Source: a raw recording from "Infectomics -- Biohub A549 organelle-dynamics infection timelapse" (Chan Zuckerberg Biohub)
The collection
Live A549 human lung adenocarcinoma cells carrying fluorescent reporters are filmed in 3D over time on Mantis, a combined label-free and light-sheet microscope, to follow organelles and cell structures with and without flavivirus infection. With this marker, 30 fields were filmed with Zika virus (MOI 5) and 6 without virus.

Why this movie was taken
It is one field of the uninfected control (well D6; no virus or vehicle added). Fields of this well can overlap, so they are not independent replicates. Left: fluorescence, green = G3BP1 (cytosolic; gathers in stress granules), magenta = pAL17, a viral infection reporter; from general knowledge, not the record, such sensors are anchored in the endoplasmic reticulum and move into the nucleus once cut by viral protease. Right: label-free phase, same field, one plane; not recorded in frame 2. 55 frames, 30 min apart, 3 to 30 h after the other wells were infected; 0.227 µm per pixel. Fluorescence is a projection that may not span the whole cell depth, with fixed contrast and gamma 0.7; bright parts can saturate. No bleaching, drift or focus correction. Not chosen for its content; may be uneventful.

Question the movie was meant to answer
Without virus, how do G3BP1, the infection reporter and the cells' shape, number and arrangement behave over 27 h, as a baseline for the infected wells?

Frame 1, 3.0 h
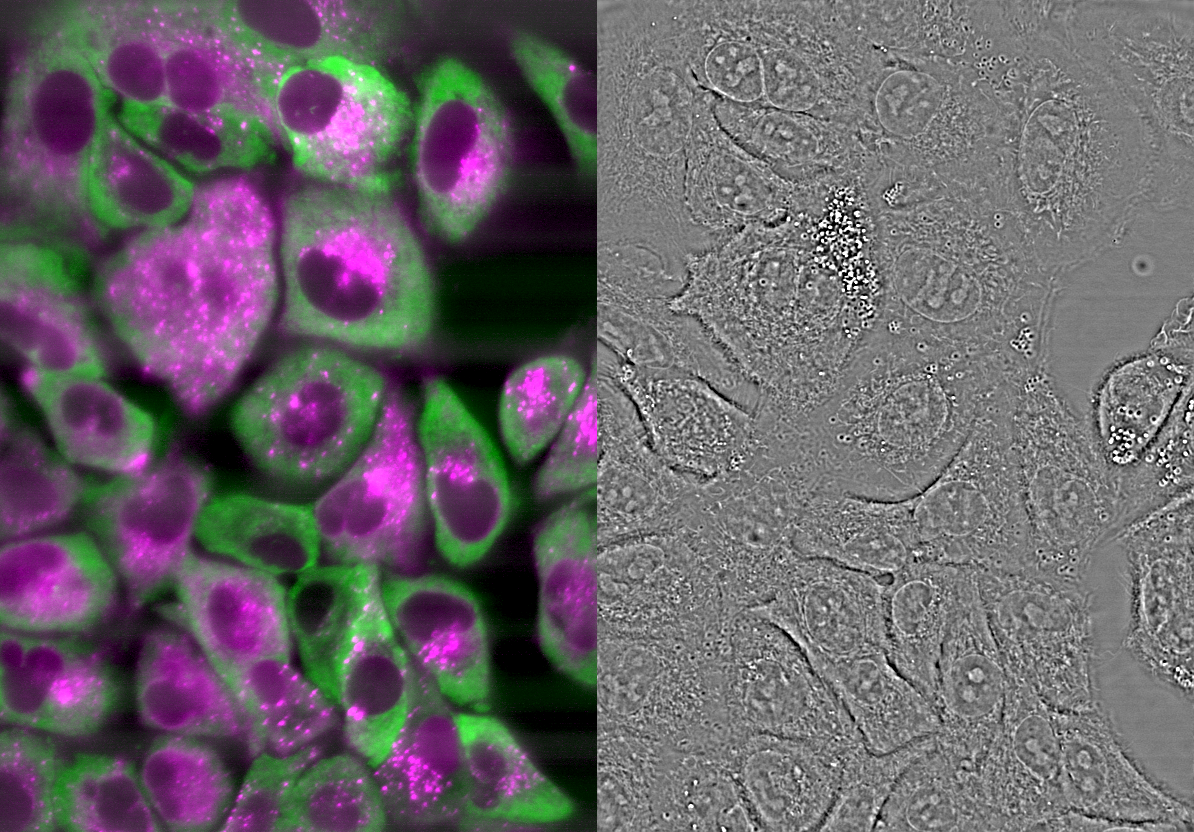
These A549 cells, an epithelial line from a lung adenocarcinoma, form a patchy sheet with two reporters that read out different parts of the response to virus. G3BP1 is an RNA-binding protein that normally stays dispersed in the cytosol; when translation initiation stalls, it condenses with untranslated mRNA into stress granules. pAL17 probably sits on ER membranes until a viral protease cuts it and releases a fragment into the nucleus. With no virus here, the movie tests how much either reporter changes through growth, crowding, migration or imaging alone.

The cells look unstressed: G3BP1 fills the cytoplasm smoothly and is excluded from nuclei, with no clear granules. Its level differs widely between neighbours, probably from unequal reporter expression. pAL17 forms a haze plus bright puncta, often packed beside the nucleus, perhaps in Golgi or lysosomal compartments rather than ER alone. Most nuclei are darker than that cluster, but some carry moderate signal, which projected cytoplasm above or below could supply, so it cannot be read as cleavage.

Phase shows flat, spread cells with intact nuclei and nucleoli, touching neighbours but bordering open space where they could spread. One large cell, rich in pAL17 and poor in G3BP1, has refractile granules along one edge, possibly lipid droplets or vacuoles.

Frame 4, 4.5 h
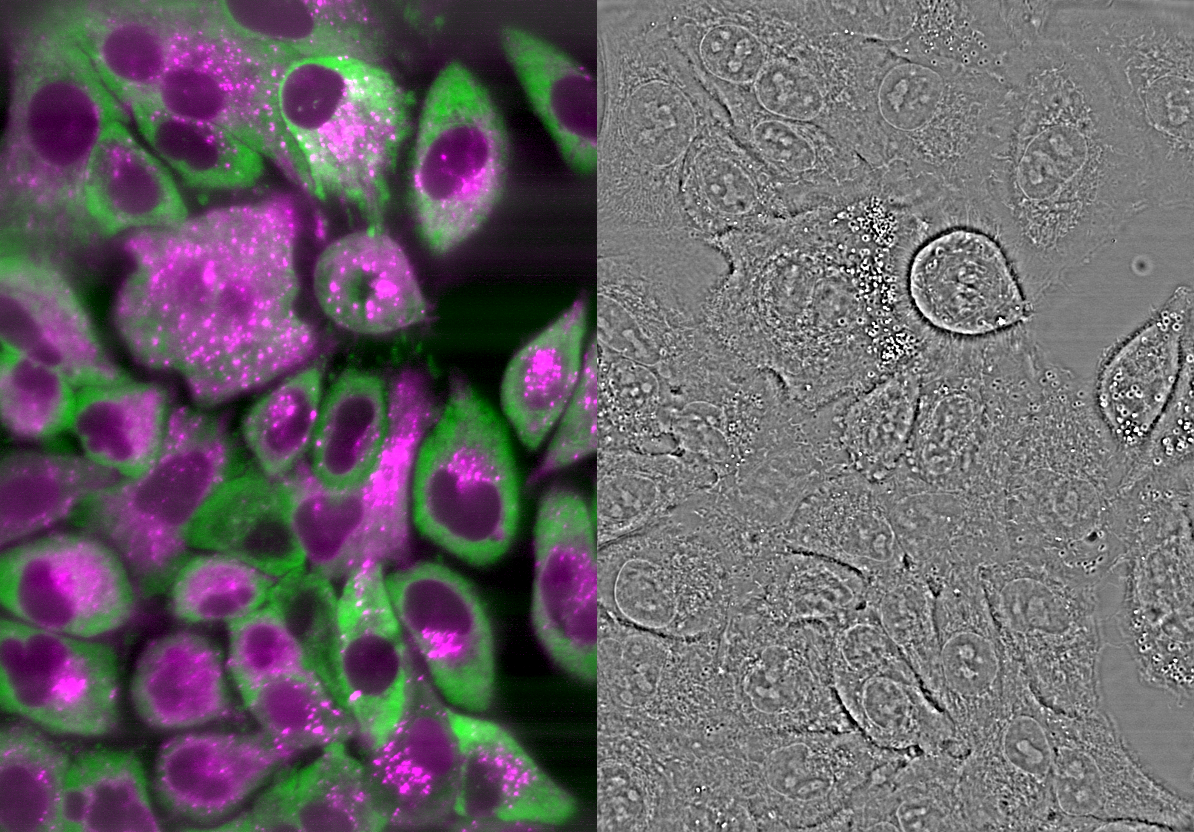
The sheet is proliferating: three cells complete division in this interval and a fourth has just rounded up. The cell below the large pAL17-rich one was a flat interphase cell at 3.0 h, a compact sphere at 3.5 h, two small blebbing daughters at 4.0 h, and two respreading cells with re-formed nuclei by 4.5 h. Two further cells, at the left edge and lower in the sheet, also yield daughter pairs.

At 4.5 h the neighbour of the large cell is a bright-edged sphere in phase, trailing G3BP1-containing strands, probably retraction fibres. Its sharp nuclear outline is gone, and G3BP1 occupies a small central zone poor in pAL17. Nuclear envelope breakdown would explain this, with condensed chromosomes excluding membranes.

One daughter of the first pair carries more pAL17 puncta, so division may add to reporter heterogeneity. The large cell bulges into vacated space. No G3BP1 granules are evident, even during mitosis, so rounding alone should not be scored as stress or infection.

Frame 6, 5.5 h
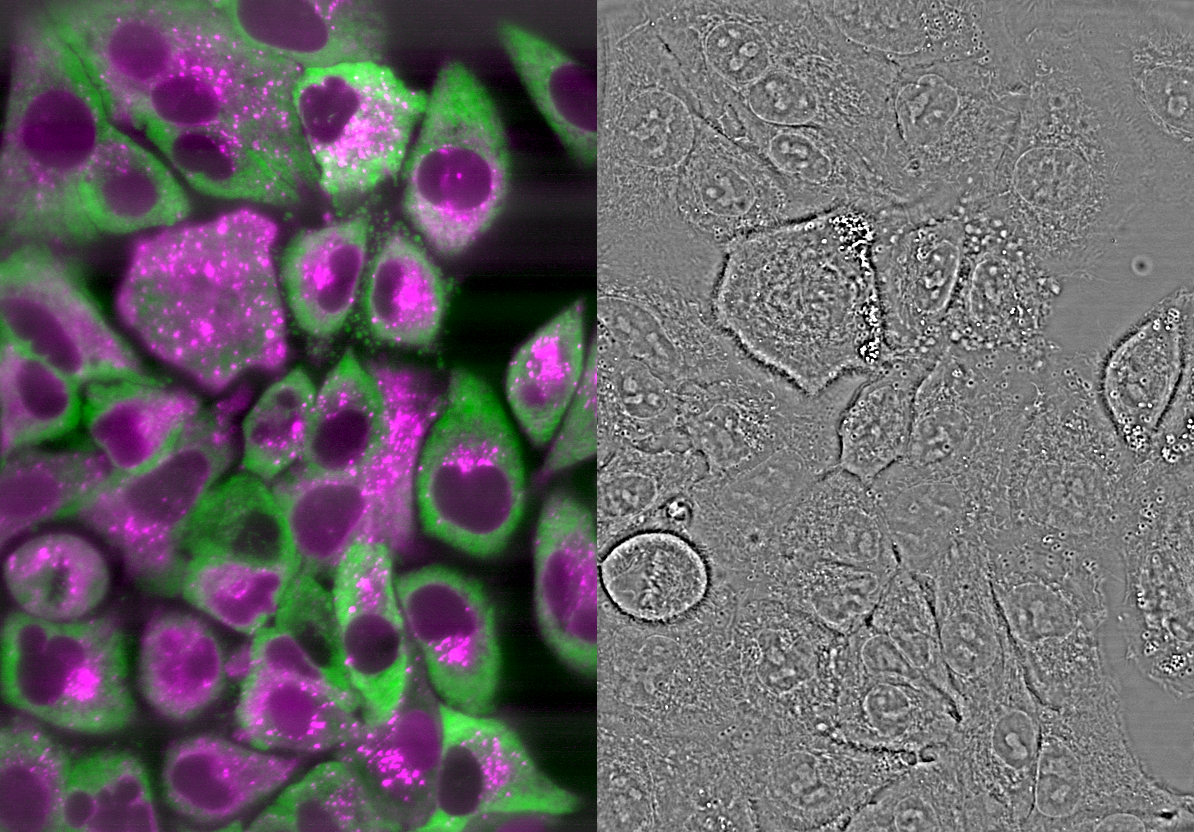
Division continues. The rounded neighbour of the large cell becomes two compact daughters at 5.0 h, and by 5.5 h both have respread with clear nuclei that exclude G3BP1. A cell at the left edge, flat at 5.0 h, is now a sphere crossed by a band poor in pAL17, with a matching bar in phase. This is probably a metaphase plate, with membranes kept off the chromosomes.

At 5.0 h one daughter seemed to hold most of the bright pAL17, but by 5.5 h both have perinuclear clusters, so some of that asymmetry was probably depth or shape, which weakens my suggestion of unequal inheritance.

Small G3BP1-positive dots ring the daughters, beyond their main bodies, where phase shows round vesicles. They are more likely blebs or retraction-fibre remnants than stress granules, and could fool automated scoring.

The pAL17-rich large cell has contracted, gaining a thick phase edge and losing clear nuclear outlines. It may be starting mitotic rounding, or simply retracting.

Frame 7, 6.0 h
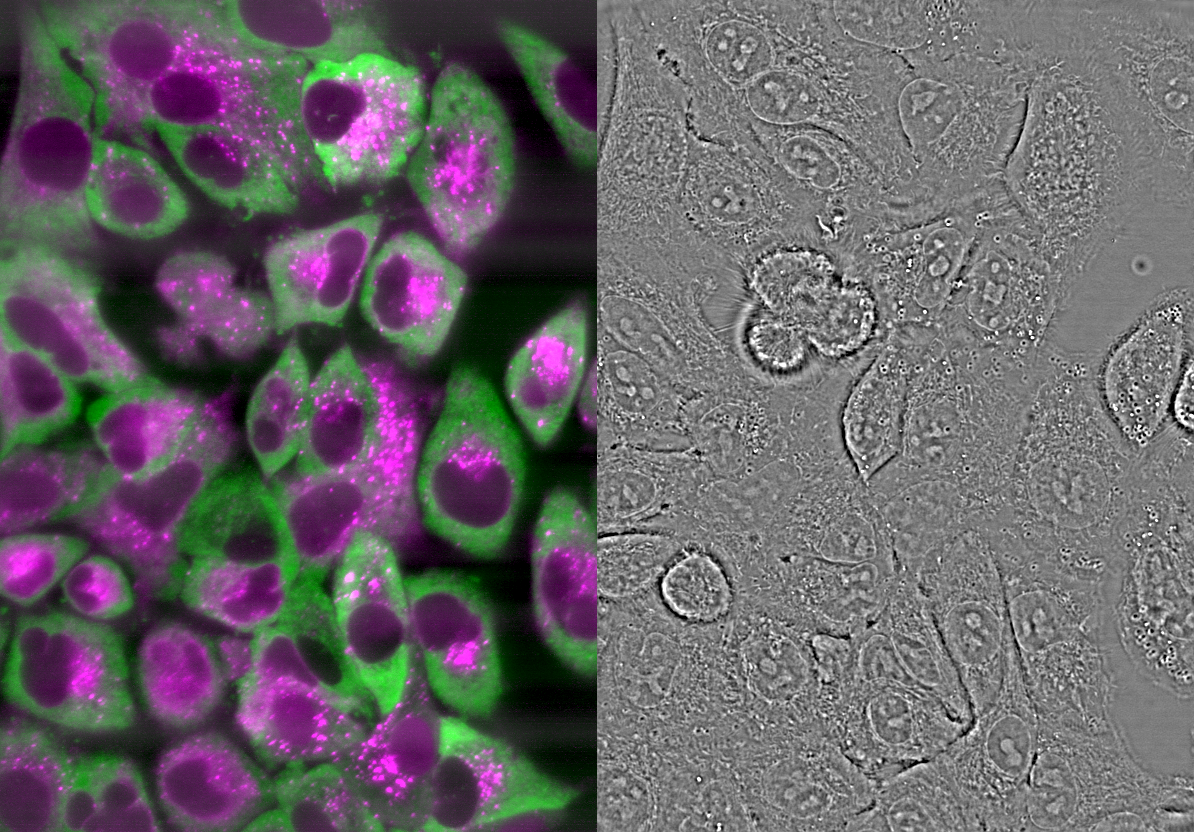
The left-edge sphere has divided: two separate daughters, each with a bright pAL17 cluster, replace it, supporting the metaphase-plate reading. The large pAL17-rich cell has rounded abruptly into about three unequal lobes with fine fibres radiating over the area it vacated, so it did not simply retract. Its nuclear outlines were already lost at 5.5 h, so this may be a multipolar division of a large, perhaps polyploid cell. Apoptotic blebbing is the main alternative; whether the lobes separate and respread should decide it. Its weaker fluorescence may only mean that it now rises beyond the projected depth.

In the upper right, another cell has thickened and lost its sharp nucleus, and pAL17 puncta now occupy the centre. Early mitosis with nuclear envelope breakdown is likely, and could mimic reporter cleavage.

The daughters beside the lobed cell have spread further, and most surrounding G3BP1 dots have disappeared, consistent with transient blebs or fibre remnants.

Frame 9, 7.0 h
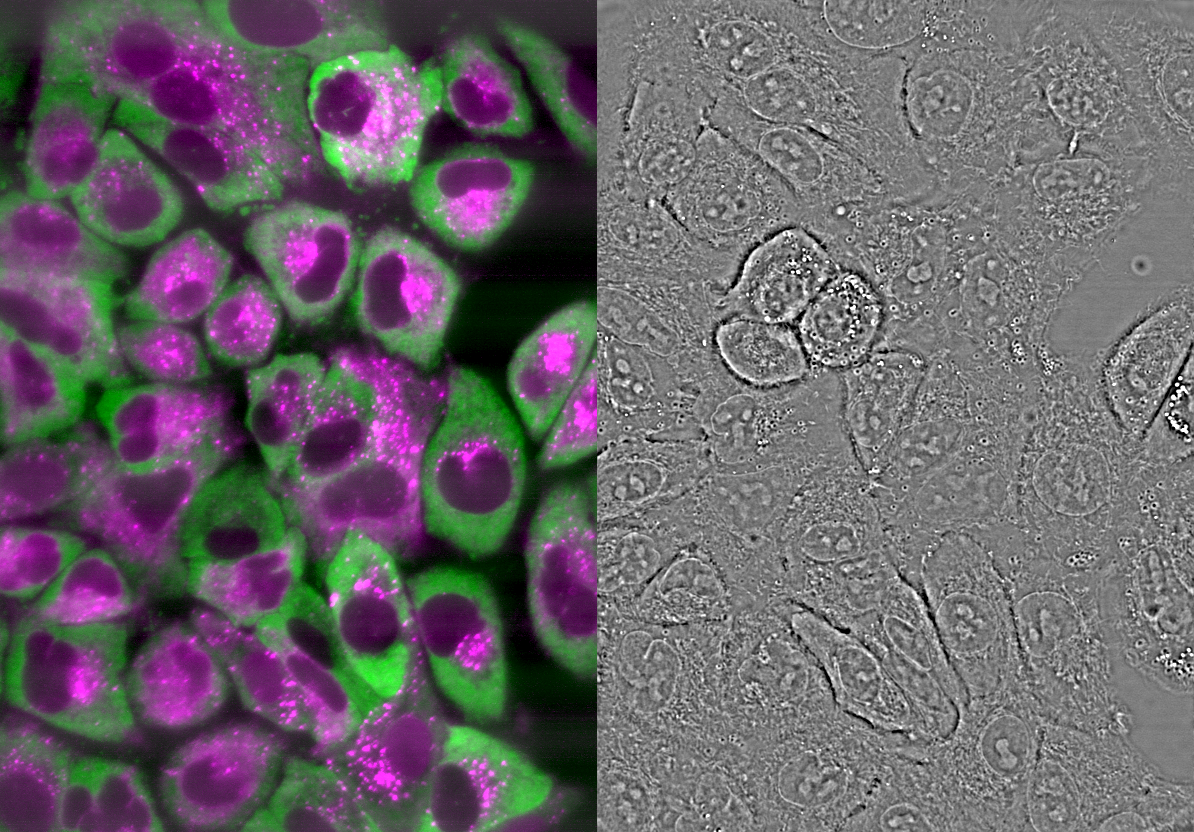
The large cell's lobes have become three compact bodies with distinct borders, which supports multipolar division over apoptotic blebbing. By 6.5 h they have smooth outlines, and by 7.0 h phase shows nuclei in them, though they stay pressed together and nothing here shows that abscission is complete. Three spindle poles could have arisen from extra centrosomes, which polyploid cells often carry; unequal chromosome shares are then likely, but neither marker reports DNA.

The upper-right cell also divided, confirming that its lost nuclear outline was mitotic. At 6.5 h its two blebbing daughters contain dark zones that exclude pAL17, probably condensed chromosomes; by 7.0 h both are flat, with G3BP1-free nuclei and pAL17 clusters. A thin refractile link between them is probably the midbody bridge.

At the upper left edge, a spread cell rounds up by 6.5 h, and two nucleated cells lie there by 7.0 h, probably its daughters.

The recent left-edge daughters have flattened too. G3BP1 remains diffuse in cell bodies, so rapid division does not produce evident stress granules.

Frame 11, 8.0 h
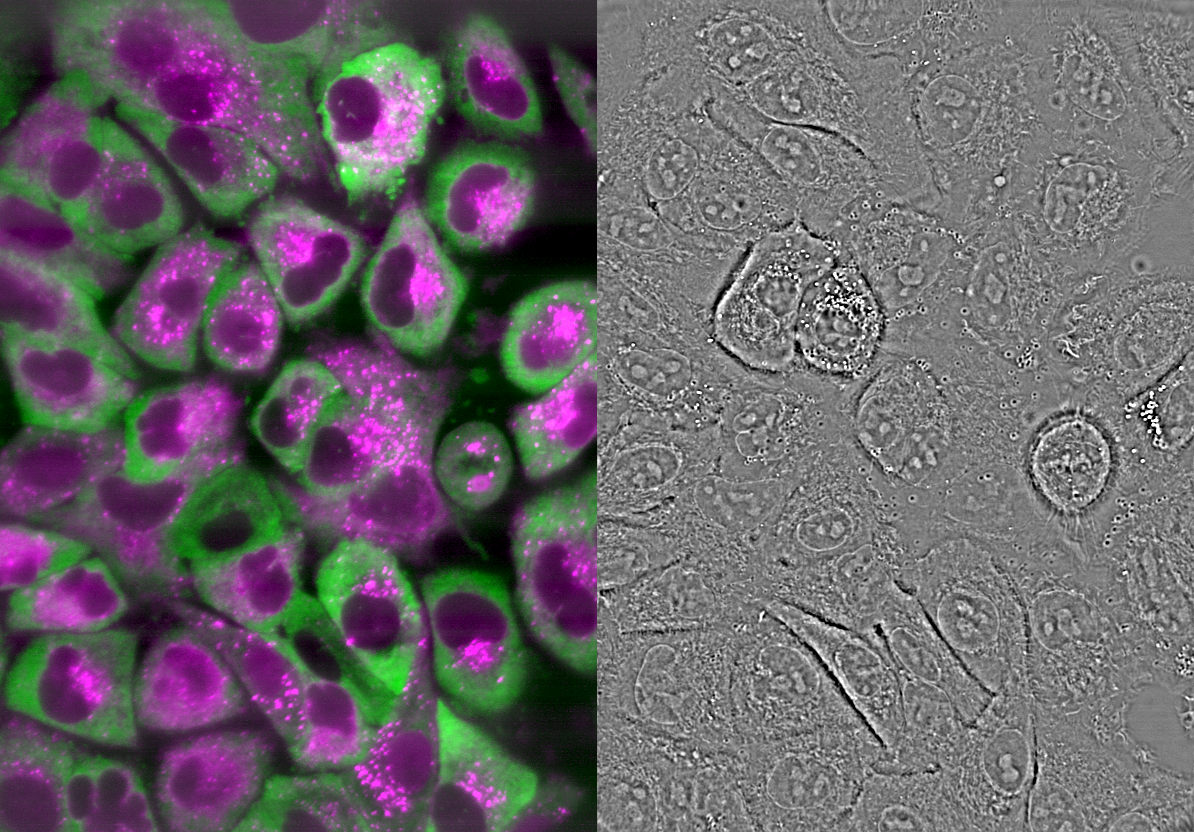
The three-way division of the large cell is partly undoing itself. Two of the three bodies merge into one larger cell by 7.5 h, while the third keeps its boundary. At 8.0 h phase suggests two nuclei in the merged cell. Probably one cleavage furrow regressed before abscission; in chrysotile-treated human cells, the products of multipolar divisions also often merge again (PMC4891019). Fusion of finished cells is less likely. A binucleate cell can thus arise here without virus.

A G3BP1-rich cell on the right enters mitosis. Still spread at 7.5 h, with pAL17 puncta in notches of its nucleus, it is by 8.0 h a sphere ringed by retraction fibres. Its pAL17 sits in two opposed groups flanking a darker band, probably vesicles around the spindle poles with chromosomes between.

Phase shows cells at the right edge flattening and thin cytoplasm covering most of the open space. The bright G3BP1 knobs beside the brightest cell lie at its margin, so blebs or protrusions are likelier than stress granules.

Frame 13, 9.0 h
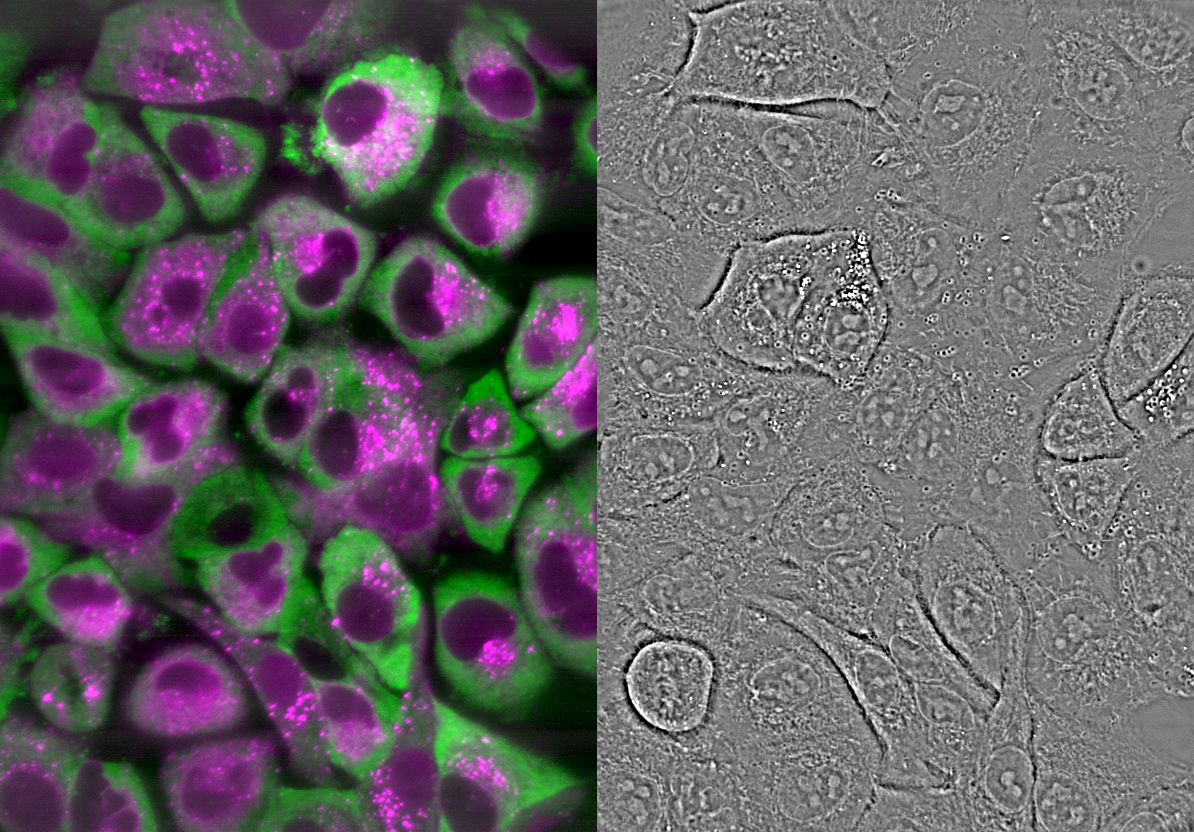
Cells are still cycling through mitosis. The G3BP1-rich sphere on the right divided by 8.5 h, supporting the reading of two pole-associated vesicle groups. By 9.0 h its daughters are flattening into angular cells pressed together along their new border, each with a central pAL17 cluster and nucleoli visible again in phase.

A lower-left cell, still flat at 8.5 h, is now a sphere with pAL17 groups on opposite sides of a bar visible in phase, probably a metaphase plate.

At the upper left, a large cell that appeared binucleate has contracted to a thick-edged body. Its nuclear outlines are gone and pAL17 puncta fill its centre, so both nuclei have probably broken down together. As in the earlier large cell, extra centrosomes could make this division multipolar.

The brightest cell's G3BP1 knobs have gone from its lower margin, and a ruffled patch has appeared where that contracting neighbour withdrew, favouring protrusions over stress granules. The earlier three-way division's unmerged product has respread beside the merged cell.

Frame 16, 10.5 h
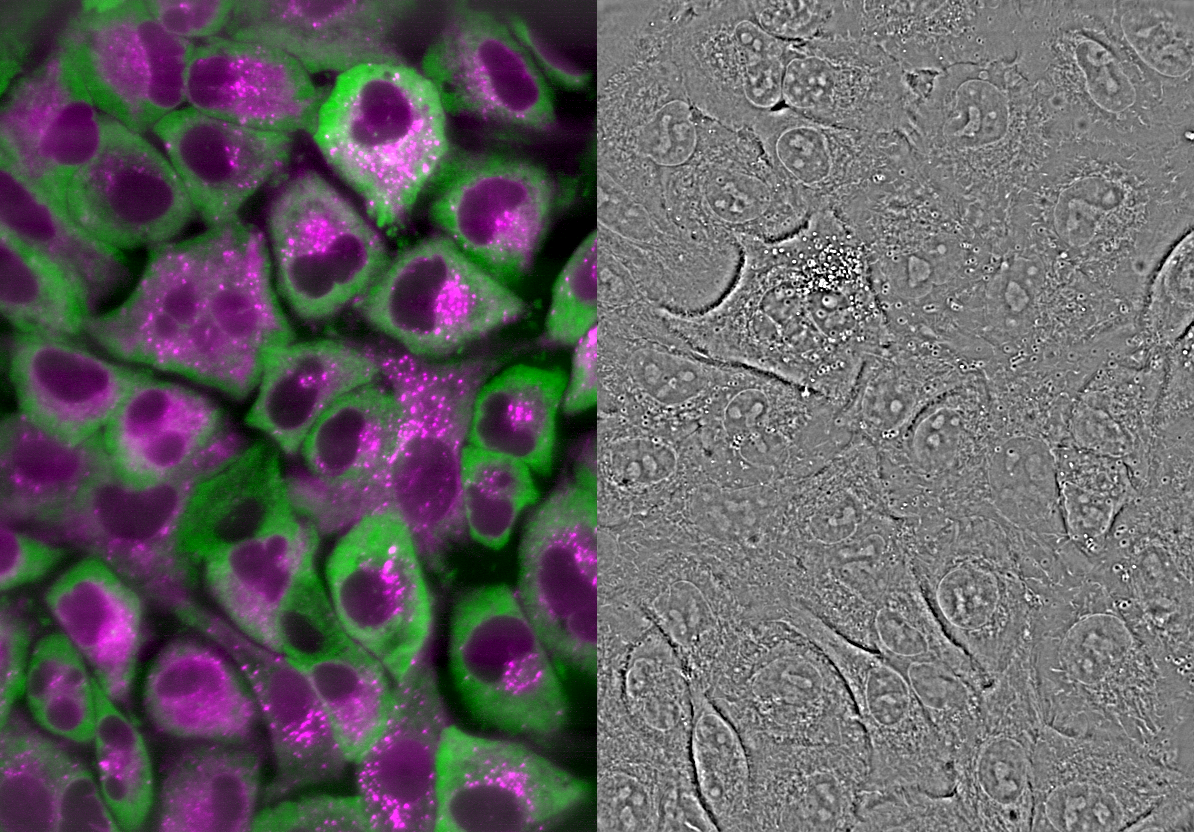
The earlier three-way division now appears to have failed completely. The third product respread beside the merged cell at 9.0 h, but its border disappears by 9.5 h and stays absent, leaving one broad cell with at least two, perhaps three, nuclear profiles inside a shared cytoplasm. The last cytoplasmic bridge probably never abscised and reopened as the cells spread; overlapping cells or fusion are less likely. The 9.0 h picture of separate neighbours was therefore temporary.

The contracting upper-left cell rounds up fully at 9.5 h and probably divides three ways. By 10.0 h two nucleated products lie side by side, and a third compact body has appeared at the top edge where none was visible before; by 10.5 h it has a nucleus and a pAL17 cluster and abuts the left product. A neighbour entering the field at that moment is the alternative. The lower-left cell also divides by 9.5 h, supporting the metaphase-plate reading, and its daughters elongate between neighbours, each with a lobed or double nuclear profile.

The brightest cell regrows G3BP1-containing knobs along its lower margin, again consistent with dynamic protrusions. No cytoplasmic stress granules are evident, and pAL17 remains mostly perinuclear.

